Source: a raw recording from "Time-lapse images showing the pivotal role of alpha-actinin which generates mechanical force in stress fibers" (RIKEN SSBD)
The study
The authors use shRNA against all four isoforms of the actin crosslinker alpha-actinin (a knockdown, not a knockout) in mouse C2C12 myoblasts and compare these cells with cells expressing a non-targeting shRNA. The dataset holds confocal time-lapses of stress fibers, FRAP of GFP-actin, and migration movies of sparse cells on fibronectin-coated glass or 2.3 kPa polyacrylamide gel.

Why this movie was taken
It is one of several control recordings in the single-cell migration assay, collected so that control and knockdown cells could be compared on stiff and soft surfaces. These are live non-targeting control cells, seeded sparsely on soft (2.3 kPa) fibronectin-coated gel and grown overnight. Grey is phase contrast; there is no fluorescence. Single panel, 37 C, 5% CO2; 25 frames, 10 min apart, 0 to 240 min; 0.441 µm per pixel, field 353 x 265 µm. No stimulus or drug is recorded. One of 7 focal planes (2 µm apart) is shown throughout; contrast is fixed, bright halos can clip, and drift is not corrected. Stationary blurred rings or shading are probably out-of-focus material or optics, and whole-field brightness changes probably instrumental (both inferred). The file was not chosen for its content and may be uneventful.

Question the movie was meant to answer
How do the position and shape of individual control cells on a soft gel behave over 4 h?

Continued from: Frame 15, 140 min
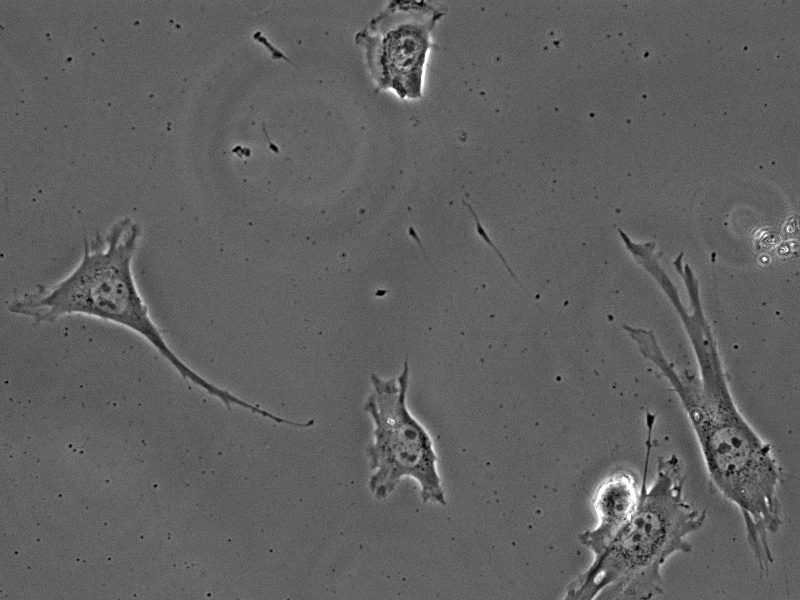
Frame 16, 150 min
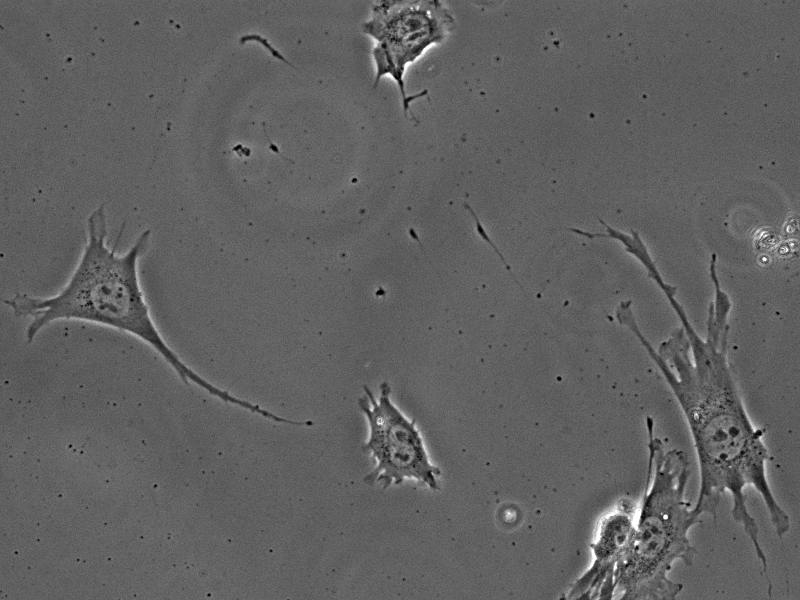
The right-hand cell turns its new polarity into some movement: its nucleus advances about 6 µm, the most since 50 min, as its longest upper process reaches about 20 µm farther and thins, and fresh lamella fills the gap between processes. Yet the rear holds on through several lower processes and spreads toward the large neighbour, touching or overlapping it again, so contact does not durably steer either cell.

The bright-edged cell respreads. Its halo shrinks, it flattens alongside the neighbour, and its nucleoli show, making death or mitotic rounding less likely; reversible loss of adhesion fits better. Its body shifts about 16 µm farther down the neighbour.

The upper cell's nucleus moves another 11-12 µm, but its blunt rear becomes a tapered strand with a branched tip lying beyond the former edge. Rear actin assembly, not just stretching of a held adhesion, is therefore probable.

The isolated cell splits its front into narrower projections without advancing. The compact cell loses its narrow upper process, stays spiky and moves about 5 µm.

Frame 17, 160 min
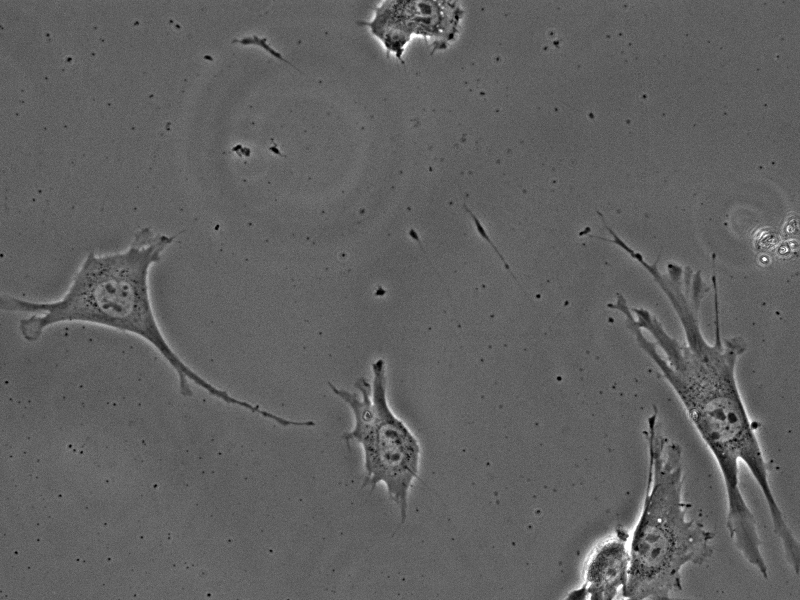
The right-hand cell now frees part of its rear and turns polarity into translocation. Its nucleus advances about 8 µm along the cell axis as the lamella overlapping the large neighbour withdraws and the broad rear narrows into two tapered processes. Their smooth, forked margin suggests that myosin II is drawing in the edge between the remaining adhesions. The front still turns over: its longest process thins and loses its flared end, while a new fan opens beside the shaft and the shorter process forks. Forward movement therefore tolerates partial loss of the leading tip.

The upper cell withdraws its rear strand by about 23 µm, leaving a notched edge, so any rear assembly was brief. Its nucleus shifts about 9 µm; the cell is now cut by the edge of view, but its rear and part of its nucleus remain visible.

The compact cell extends two new front processes and tapers behind, but moves only about 4 µm. The isolated cell swaps an upper projection for broader lamella, with its tail holding and its nucleus nearly still. The bright-edged cell slips about 14 µm farther down its neighbour, still strongly haloed, so its recovery remains uncertain.

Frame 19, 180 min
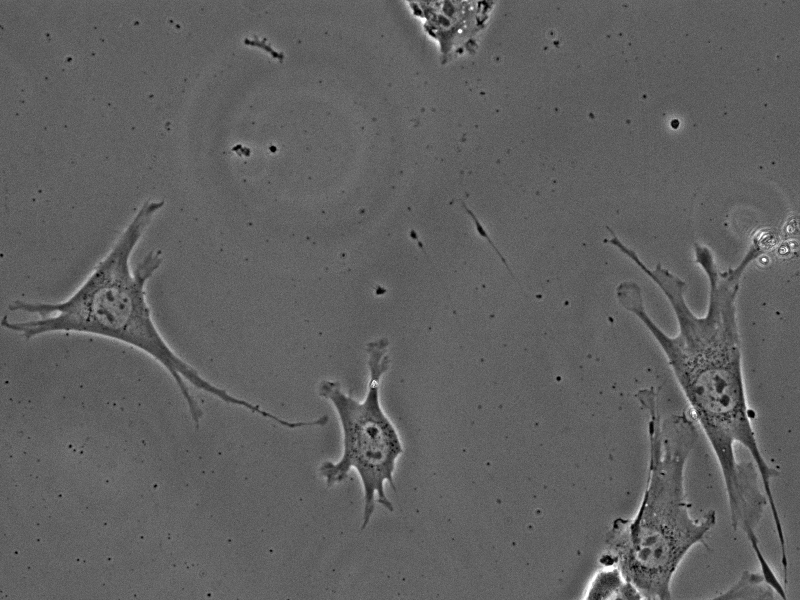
The right-hand cell sustains its translocation: its nucleus advances about 8 µm, then 5 µm more, toward the upper processes. A broad fan opens at the front by 170 min, then resolves into two arms with a smooth arc between them. Brief Rac-driven spreading followed by myosin II drawing in the unanchored margin would fit. The forked process keeps one branch, now paddle-tipped, and the rear strands thin without letting go, so full rear release is not required.

The upper cell ends its fast run and turns again: its nucleus, half in view, slides about 11 µm sideways, and its margin ruffles back toward the field.

The large neighbour extends its upper lamella about 10 µm until it touches or overlaps the right-hand cell. It also ruffles where the bright-edged cell slips mostly out of view.

The isolated cell's tail tip extends about 6 µm toward the compact cell and its side branch lengthens, so the tail is no longer merely held; actin assembly probably occurs there. Its front lamella becomes a long process, without useful advance. The compact cell shifts about 7 µm toward that tail, sprouting flared arms around it without visible contact.

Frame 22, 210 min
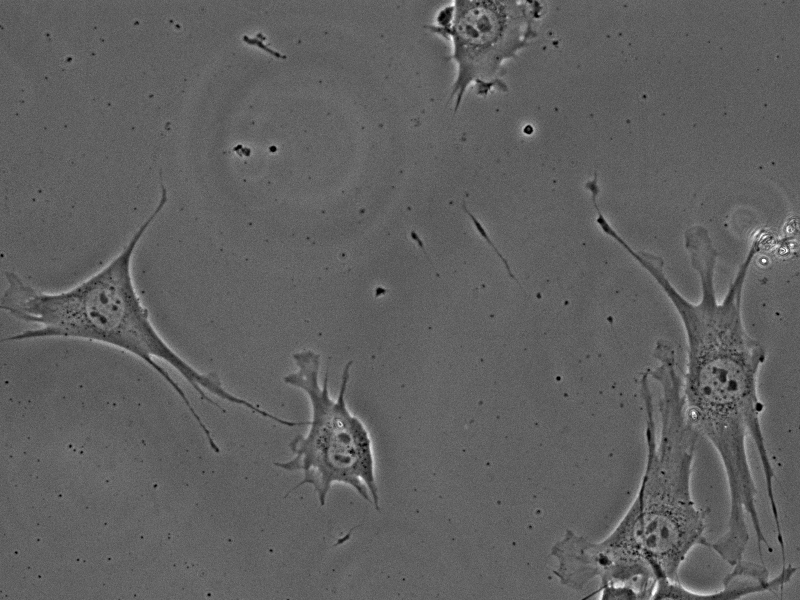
The compact cell keeps moving into contact instead of turning away. The isolated cell's tail tip meets or overlaps its margin by 190 min, yet its nucleus advances about 13 µm in all, nearly half after 200 min, with protrusions on both sides of the tail. Contact repulsion is therefore not a general rule here. The last, faster step follows withdrawal of two long rear processes, one of which leaves a fragment on the gel with no visible link: either myosin II tension broke a strand whose adhesion held, or the remaining tether is too thin to see.

The isolated cell lengthens its tail's side branch by about 16 µm, but its nucleus barely moves.

The right-hand cell replaces its forked front with one process reaching about 20 µm farther; its rear strands shorten and its nucleus advances about 5 µm. The large neighbour follows alongside, its nucleus moving about 6 µm as its upper lamella extends. It also spreads a broad side lamella, so its polarity remains divided.

The upper cell turns back: its nucleus moves about 13 µm, returning fully to view, as lobes extend widely by 200 min and then partly collapse to spikes. Its fast run thus ended in a real reversal.

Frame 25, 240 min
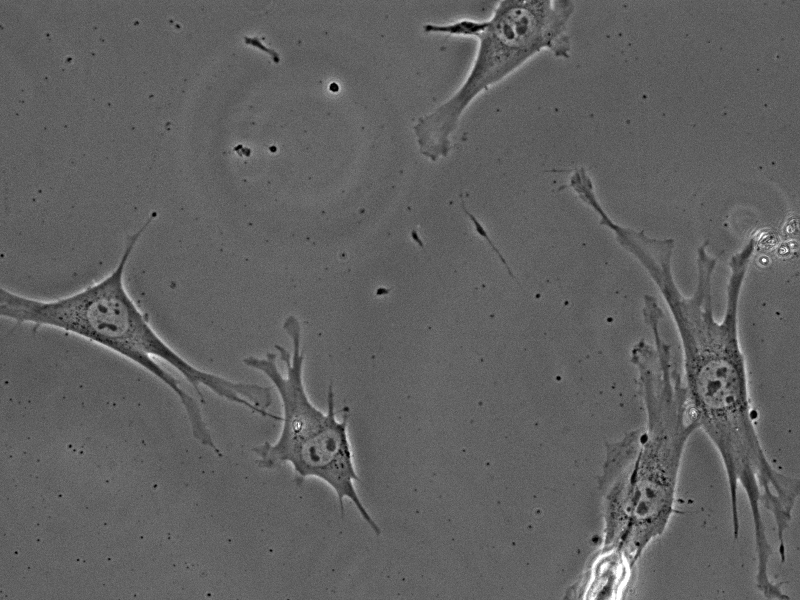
Net movement at the end again depends on whether a cell keeps one dominant front. The large neighbour resolves its divided polarity: it withdraws its broad side lamella by 220 min, narrows its rear and extends its upper lamella about 20 µm. Its nucleus speeds up, covering about 16 µm, half of it after 230 min, although a thin side lamella returns. The right-hand cell stalls as its middle front process collapses and regrows and its rear spreads again.

The compact cell moves about 10 µm toward the isolated cell, its arm meeting or overlapping the tail; contact clearly does not repel it. A thin process links it to its rear fragment by 220 min; the fragment is drawn inward and gone by 240 min, so it was probably retrieved. The isolated cell's tail now broadens into lamella, supporting actin assembly there, while its nucleus shifts only 4-5 µm.

The upper cell extends a flared process about 20 µm, yet its nucleus moves about 17 µm sideways, away from a thick, haloed process whose tip stays put: the flared process is a side branch. A haloed body rises below the neighbour as a curved arm withdraws. It meets the dark process crossing the neighbour, so it may be that process's owner and not the bright-edged cell, whose fate stays unresolved.

Over 4 h, these controls reshape continuously but travel intermittently.

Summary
These control myoblasts move by coupling actin-driven protrusion, adhesion to fibronectin and rear release, probably by myosin II contraction. On the soft gel they reshaped continuously but travelled intermittently. The upper cell reversed at 50 min, lost its link to the right-hand cell by 80 min, turned onto an old beaded strand, and made its largest step (about 22 µm) along it by 130 min; after 150 min it turned back. Rear release did not guarantee travel: the isolated cell's first tail slip came with a 12 µm step but further slipping with almost none, and most of the compact cell's 45 µm recoil at 120 min returned tail to the body. The isolated cell lost its front by 130 min and largely undid its latest advance. The right-hand cell tested directions for two hours, polarized by 140 min, then advanced with some rear processes still attached. The large neighbour retreated until about 170 min, then came back. Contacts formed and broke repeatedly without lasting repulsion. Myosin II and Rac activity, and traction, are inferred throughout, because phase contrast shows only outlines.

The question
Partly answered. Individual control cells moved very unequally. Approximate net nuclear displacements over 4 h were 24 µm for the isolated cell, 34 µm for the large neighbour, 41 µm for the right-hand cell and 91 µm for the compact cell. The upper cell was about 104 µm from its start at 150 min and, after turning back, 88 µm at 240 min; its nucleus stayed at least partly in view throughout. Shape changed faster than position, alternating between lobes, spikes, spindles and multiple arms (compare 0, 60, 100, 150 and 240 min). Net movement was greatest where one direction persisted. In one other control field on the same gel, two cells moved only about 36 and 8 µm, so the spread between cells is wide. Cell contacts and cells cut by the field edge limit the answer. A few cells, without knockdown or stiff-surface recordings, cannot show what alpha-actinin or stiffness contributes.

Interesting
1. Strands on the gel may guide cells. Two strands near the upper cell were there from 0 min. It drew a rear corner along one and left it in place at 130 min, and ran nearly parallel to the other from 110 to 140 min. The alignment is measured; guidance is moderately likely, from one cell. Elsewhere, deposits left by cells steer later movement (PMC8257581). The arm tip abandoned at 90 min also stays to 240 min, whereas the compact cell's rear fragment was probably retrieved. Membrane, actin and integrin labels, and counts of cells meeting strands, would test this.

2. Tails can become protrusive. The isolated cell's single tail at 150 min is two arms, one with lamella, by 240 min, while its nucleus barely advances. A second front could compete with the first. The shape change is certain; competition is moderately likely. Rac reporters, traction microscopy or local optogenetic Rac inhibition at the tail would test it.

3. The bright-edged cell overlaps its neighbour, crawls, rounds up at 140 min and partly respreads at 150 min. Crawling over another cell with reversible adhesion loss is my best reading, with moderate confidence; partial detachment alone can drive rounding (PMC10165398). Stress remains possible, and a cell in the other control field also shrank to a haloed form. The other focal planes, a viability dye and membrane labels would distinguish them.

